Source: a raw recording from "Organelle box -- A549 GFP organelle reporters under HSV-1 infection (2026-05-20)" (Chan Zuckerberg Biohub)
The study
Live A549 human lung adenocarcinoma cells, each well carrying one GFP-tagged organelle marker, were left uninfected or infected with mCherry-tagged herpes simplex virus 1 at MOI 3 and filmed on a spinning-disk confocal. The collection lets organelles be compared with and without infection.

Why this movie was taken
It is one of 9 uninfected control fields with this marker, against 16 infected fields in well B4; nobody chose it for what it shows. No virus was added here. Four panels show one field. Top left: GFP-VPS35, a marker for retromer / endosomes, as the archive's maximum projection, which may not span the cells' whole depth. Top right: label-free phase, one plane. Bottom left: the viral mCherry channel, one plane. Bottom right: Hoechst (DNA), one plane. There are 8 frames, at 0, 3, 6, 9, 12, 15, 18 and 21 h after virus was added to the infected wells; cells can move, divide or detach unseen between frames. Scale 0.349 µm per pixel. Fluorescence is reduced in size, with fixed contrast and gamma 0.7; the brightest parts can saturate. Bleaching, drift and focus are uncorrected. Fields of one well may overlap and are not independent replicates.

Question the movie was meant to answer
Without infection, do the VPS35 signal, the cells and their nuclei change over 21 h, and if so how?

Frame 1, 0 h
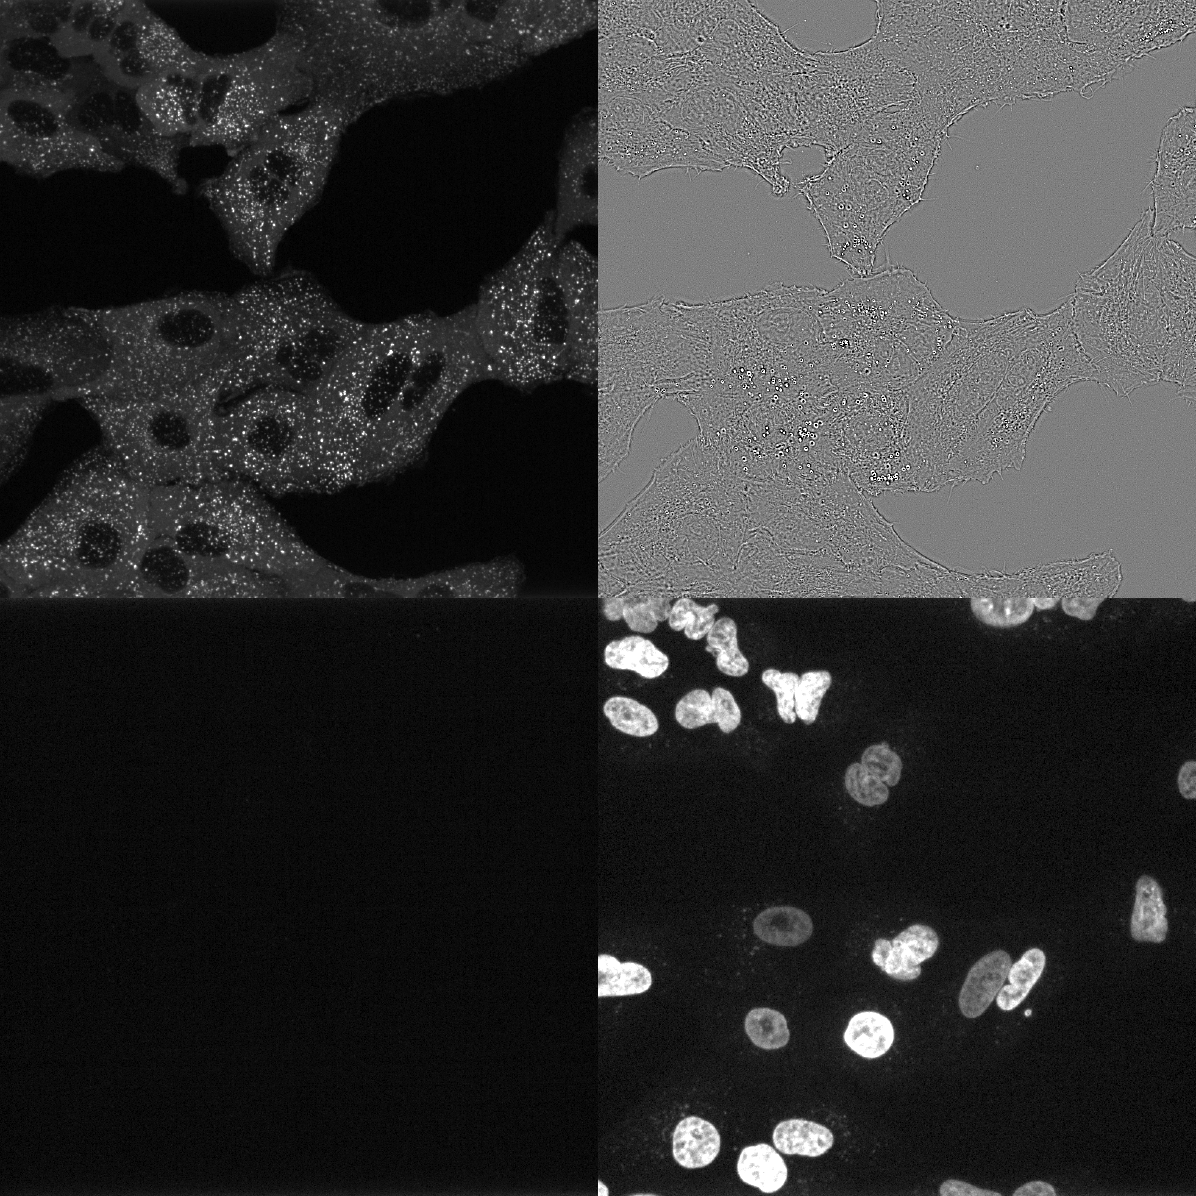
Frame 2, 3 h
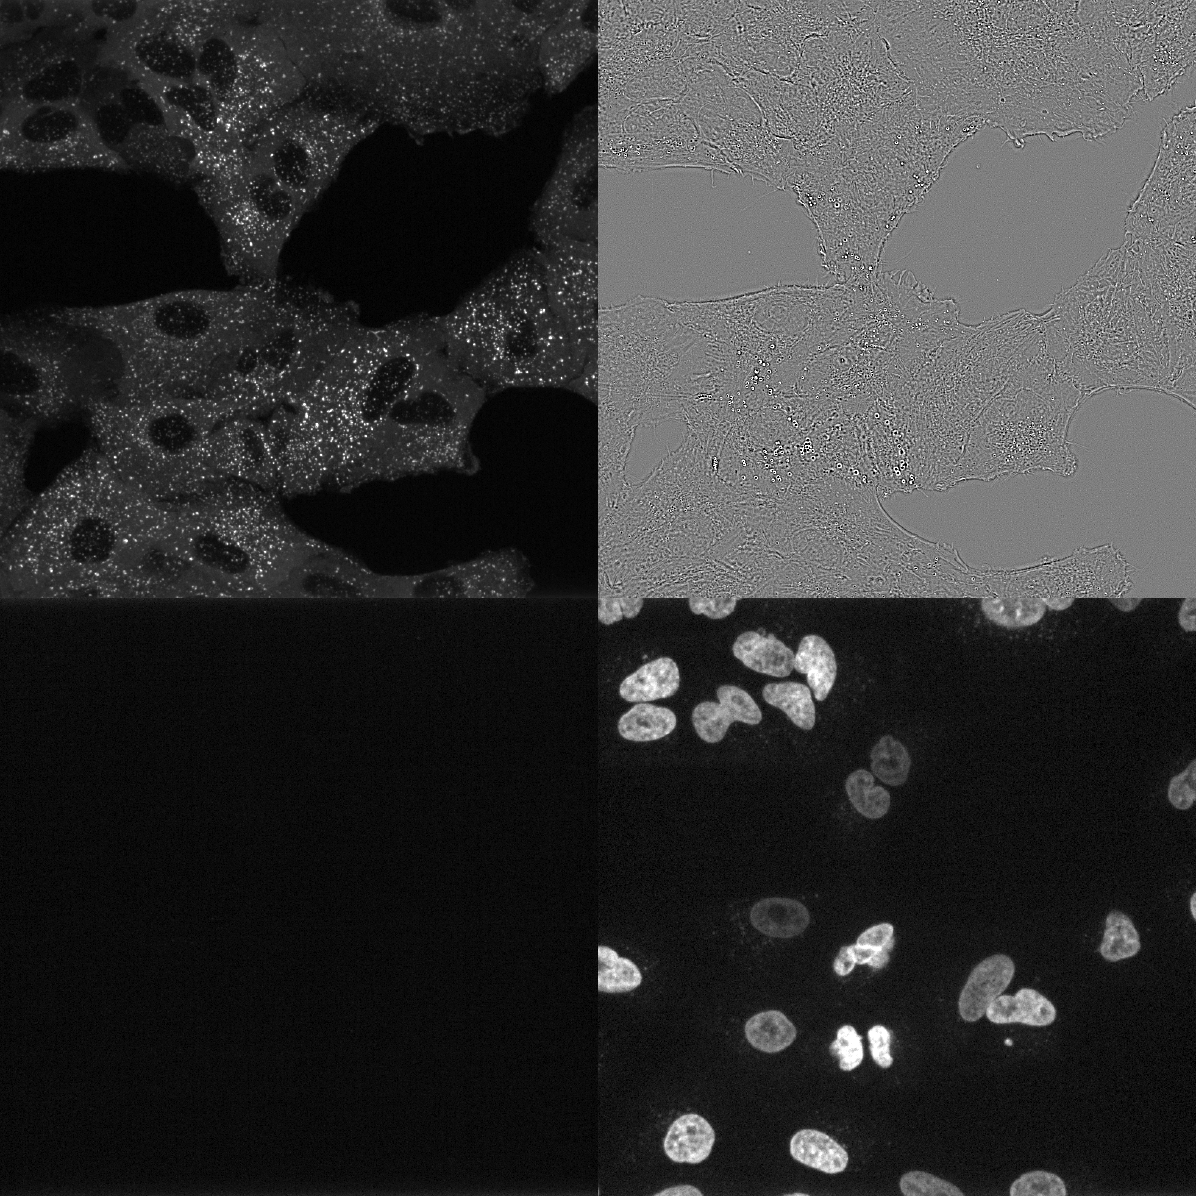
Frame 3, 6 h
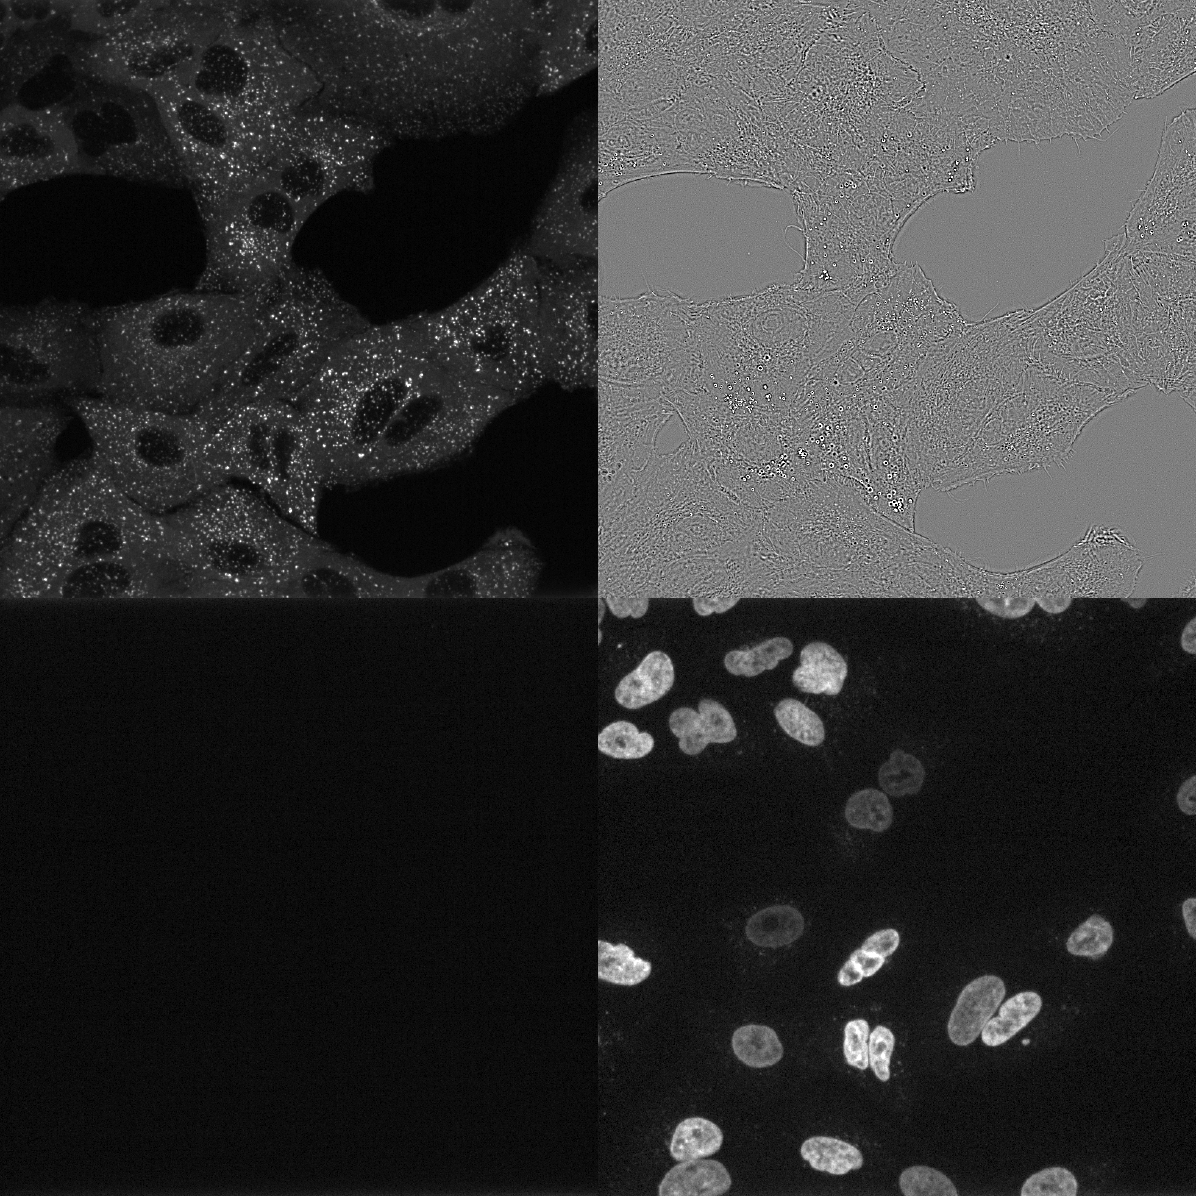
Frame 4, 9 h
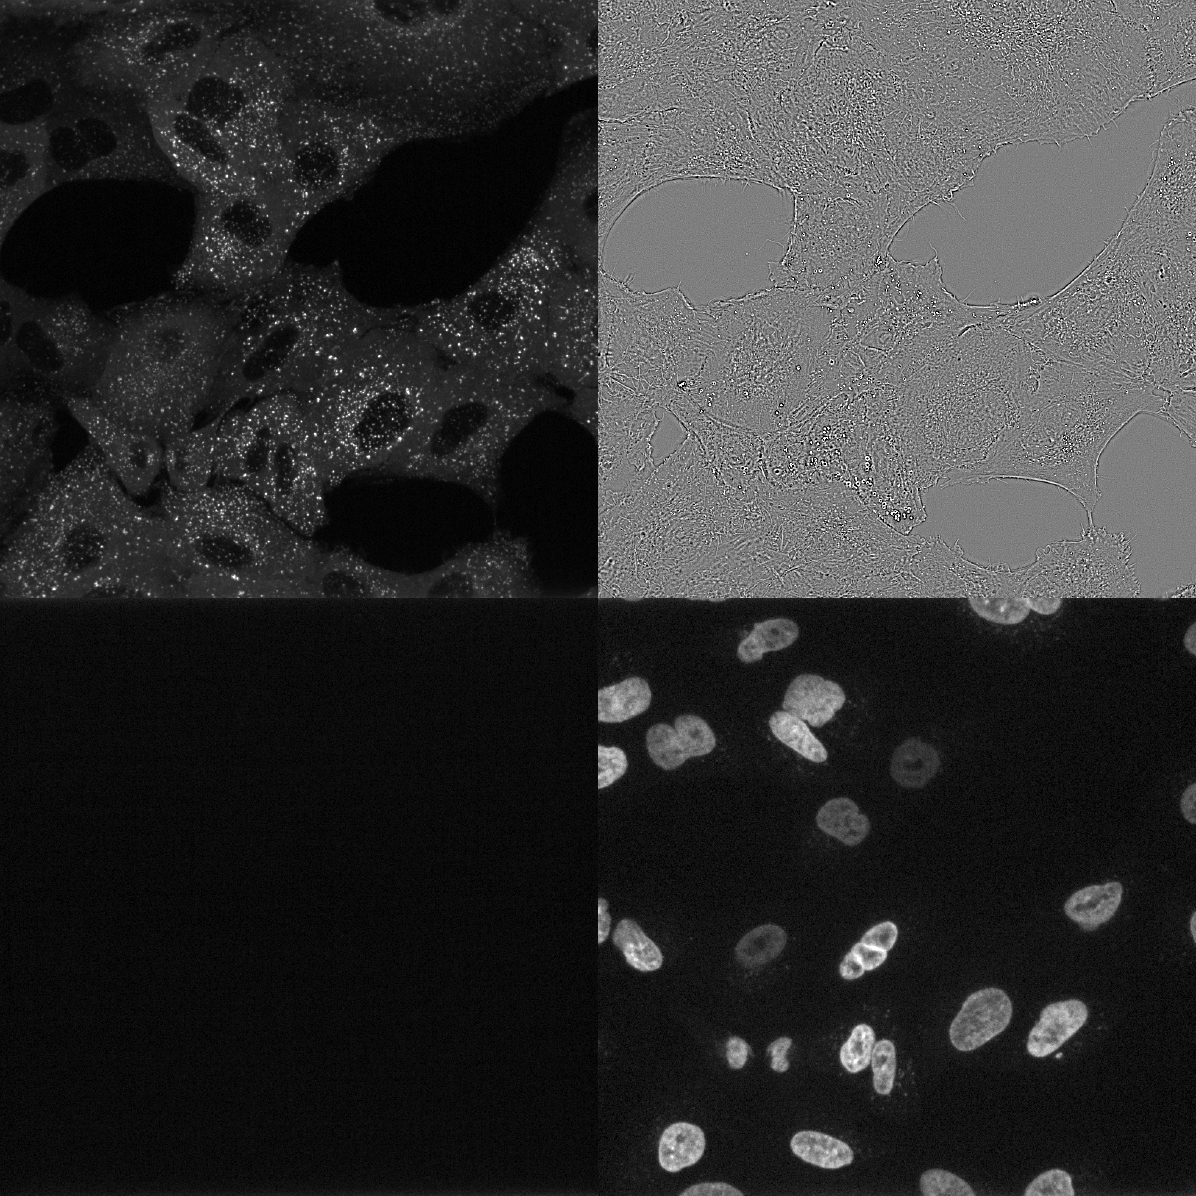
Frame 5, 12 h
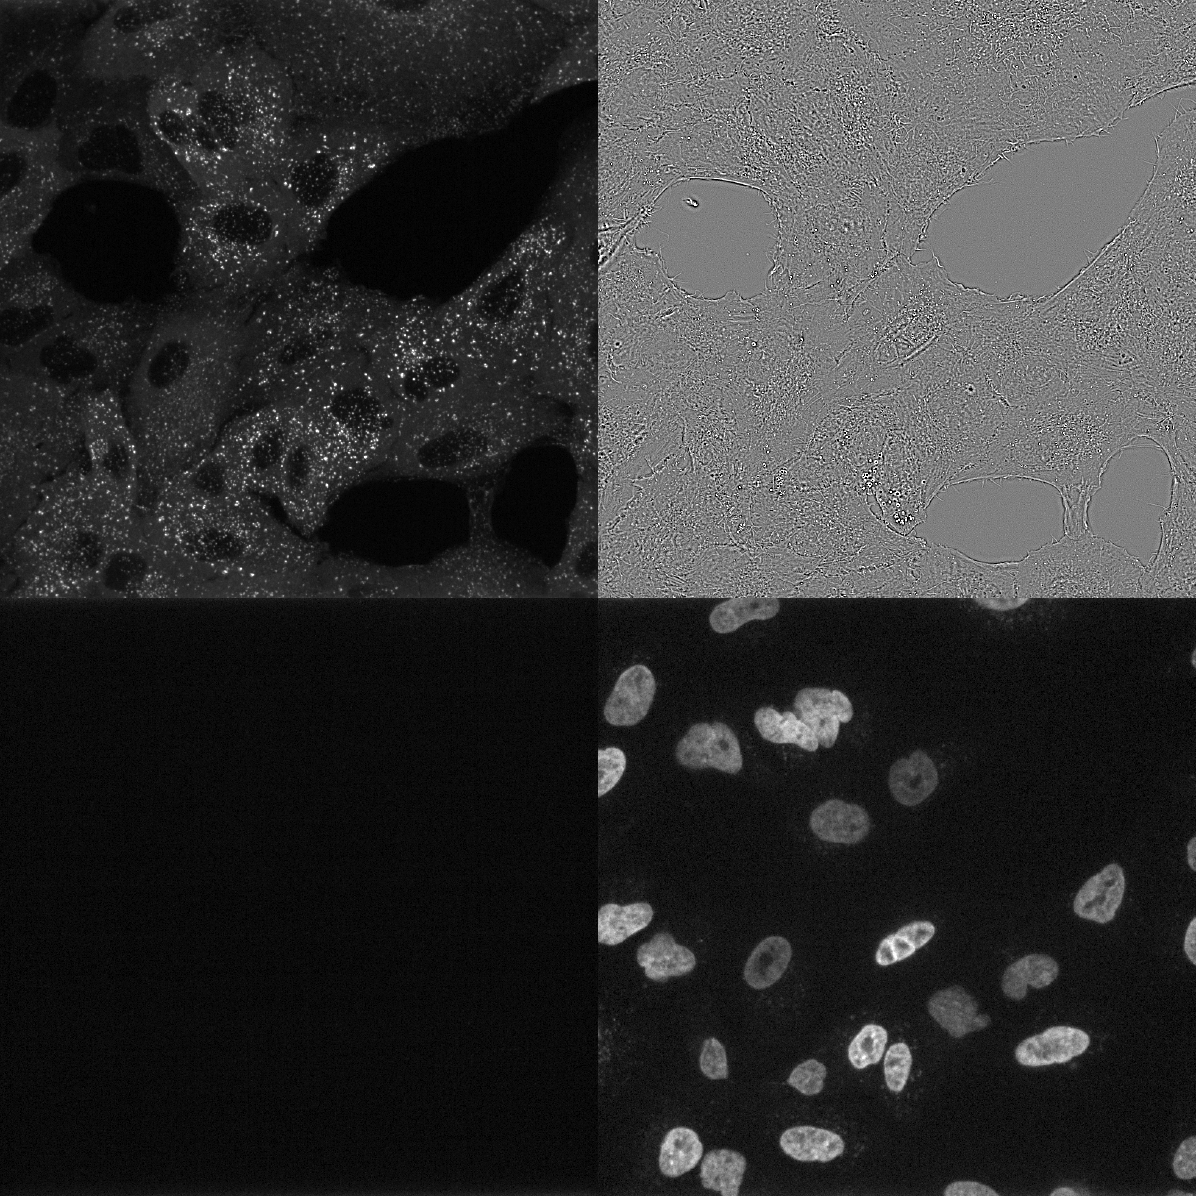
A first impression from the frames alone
Hoechst-dim cells seem to divide preferentially. Seen: about five clearly dim nuclei can be followed from 0 h, and each appears replaced by a pair by 21 h (about 9, 12, 18, 18 and 21 h; the 12 h event is only probable). Among bright nuclei a few divided (the round one by 3 h, one at the left by 21 h), but many show no division in 21 h, including the segmented nucleus, the one with the small DNA body and much of the upper-left group. Known: Hoechst with repeated short-wavelength exposure can damage DNA and slow the cycle, and ABCG2 can export the dye. Inference: cells that hold less dye may cycle more freely, so the stain itself may select which control cells proliferate, which would matter for every control-versus-infected comparison. Counts are small and by eye, and dimness may partly reflect ploidy, cycle stage or focal plane.

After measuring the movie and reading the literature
Brightly DNA-stained cells rarely divide later
Across four fields of one uninfected well, 38 of 48 lung cancer cells with lower starting Hoechst DNA dye divided between 9 and 21 hours, against 5 of 31 with higher dye that had not already divided by 6 hours; whether the dye stops cells or merely marks cells that had already stopped is untested.

Said first: cause cannot be tested here. That needs wells without dye or light, a dye-dose series, damage markers and an efflux inhibitor. All counts come from one well, read by one person who was only partly blind to brightness.

A dividing cell must copy its DNA and pass damage checkpoints, and Hoechst sits in that DNA. The first reader noticed that the dim nuclei of one uninfected field all seemed to divide. They do: 5 of 5 named nuclei give pairs at 9 to 21 h, one only probably, whereas 2 of 11 brighter nuclei divide.

I followed nuclei in three more control fields on brightness-equalised sheets. A cut taken from the first field alone, applied to these, gives 30 of 40 dimmer nuclei dividing after 6 h against 6 of 23 brighter ones (p=0.0002). One of the three fields is not significant alone (p=0.15). Over all 83 nuclei, 24 of 29 in the dimmest third divided against 6 of 26 in the brightest. Reversing every uncertain call, dropping abnormal nuclei, or counting lost nuclei against the claim leaves it standing.

The title needs narrowing. Dim cells are not specially favoured, since there is no gradient below 130. Bright cells stop: at 3 h, 1 of the 20 brightest later divides, against 42 of 59 others. All four divisions by 6 h were in bright nuclei. Against the claim, 10 dimmer nuclei never divide and 7 brighter ones divide late.

Could the data handling have made this? Dropping nuclei saturated at 0 h leaves a trend that is not significant (p=0.11). Measured at 3 h, where few saturate, the link holds among unsaturated nuclei (0.77, p=9e-5; held-out 0.71, p=0.007). Hoechst is one plane, so tall or round nuclei may be misjudged; area does not differ with fate.

I favour, at about 45%, that dye load plus light arrests cells unless they are already close to mitosis, as SiR-Hoechst does at population level (PMC5962532). Nearly as likely, about 38%, cells that had already stopped hold more dye. The nearest result, sorted Hoechst-dim A549 cells growing faster (PMC6000669), and variable A549 efflux (PMC5113006) fit that rival.

The record has no paper and no stain or light dose. I found no printed per-nucleus link between Hoechst and later division in a live film; toxicity and efflux are well known, so this is a new case of a known kind. In practice, these controls may not be freely cycling.

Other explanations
1. Common cause: cells already non-cycling, damaged or polyploid hold more dye, or healthy cycling cells export more. About 38%. For: several bright non-dividers are segmented, paired and round, or have cytoplasmic dye puncta; A549 efflux varies widely (PMC5113006); sorted Hoechst-dim A549 cells grew more (PMC6000669); brightness rank persists among non-dividers (rho 0.71, n=27). Against: remains when abnormal nuclei are removed (41 dividers, 18 non-dividers, 0.83). Not excluded.

2. DNA content or cycle stage. About 8%. For: eight sister-like pairs, chosen by eye, match closely; early bright dividers could be 4N. Against: medians span about tenfold; area does not differ with fate; ordinary G2 nuclei should divide soon.

3. Dye dilution by division before 0 h, so dim = already cycling. About 5%. For: summed field Hoechst is roughly flat from 9 h as nuclei increase. Against: a tenfold spread would need several divisions after staining. Staining time unknown.

4. Artefact (single plane, focus, saturation, gamma, tracking). About 4%. Against: unsaturated 3 h measure keeps it, blurred nuclei dropped and probable calls reversed keep it. For: the 0 h unsaturated subset alone is not significant, and one plane can misjudge round or tall nuclei.

5. Crowding. Small: weak with fate (p=0.08) and not separate from zero in the model.

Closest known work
NEAREST: PMC6000669 (opened): A549 Hoechst-dim side population (5.93%; 0.32% with verapamil) proliferates and forms colonies better than the rest. Same cell line and direction. Differs: flow-sorted bulk cells, explained by ABCG2 and stemness, no tracking.

PMC5962532 (opened): SiR-Hoechst causes DNA damage responses and G2 arrest; cells already in G2 still enter mitosis. Same pattern at population level; different dye, dose set per culture, no per-cell dye content against fate in the passages read.

PMC5113006 (opened): A549 Hoechst efflux varies with ABCG2, side population up to about 20%, changing with culture time. Does not link dye to division in the passages read.

PMC11468280 (opened): 57 nM Hoechst 33342 lowers proliferation; lower doses do not; phototoxicity cannot be excluded above 4x objectives. Population counts.

PMC6123973 (opened): advises adding Hoechst only at the end because of toxicity.

PMC2246598 and PMC1971566 (search openings only): Hoechst-sorted tumour cells differ in cycle stage; resistant lines hold less nuclear Hoechst.

LEFT AS NEW: only the per-nucleus link, within one stained well, between dye at the start and later division, with a ceiling at high dye and early bright dividers spared.

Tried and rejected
A graded advantage for dim cells across the whole range (none below 130, P=0.53). Nuclear area as driver. GFP-VPS35 ring, solidity and field position as drivers (no fate difference). Crowding (weak). Abnormal nuclei, sister pairs, probable calls or lost cells as sole source. Saturation as source: 0 h unsaturated subset was not significant (p=0.11 to 0.18), but the 3 h measure kept the link. First segmentation merged touching nuclei, replaced. Dye loss in dividers (median ratio 0.74) was over different intervals from non-dividers and was not used. Infected wells: not testable.

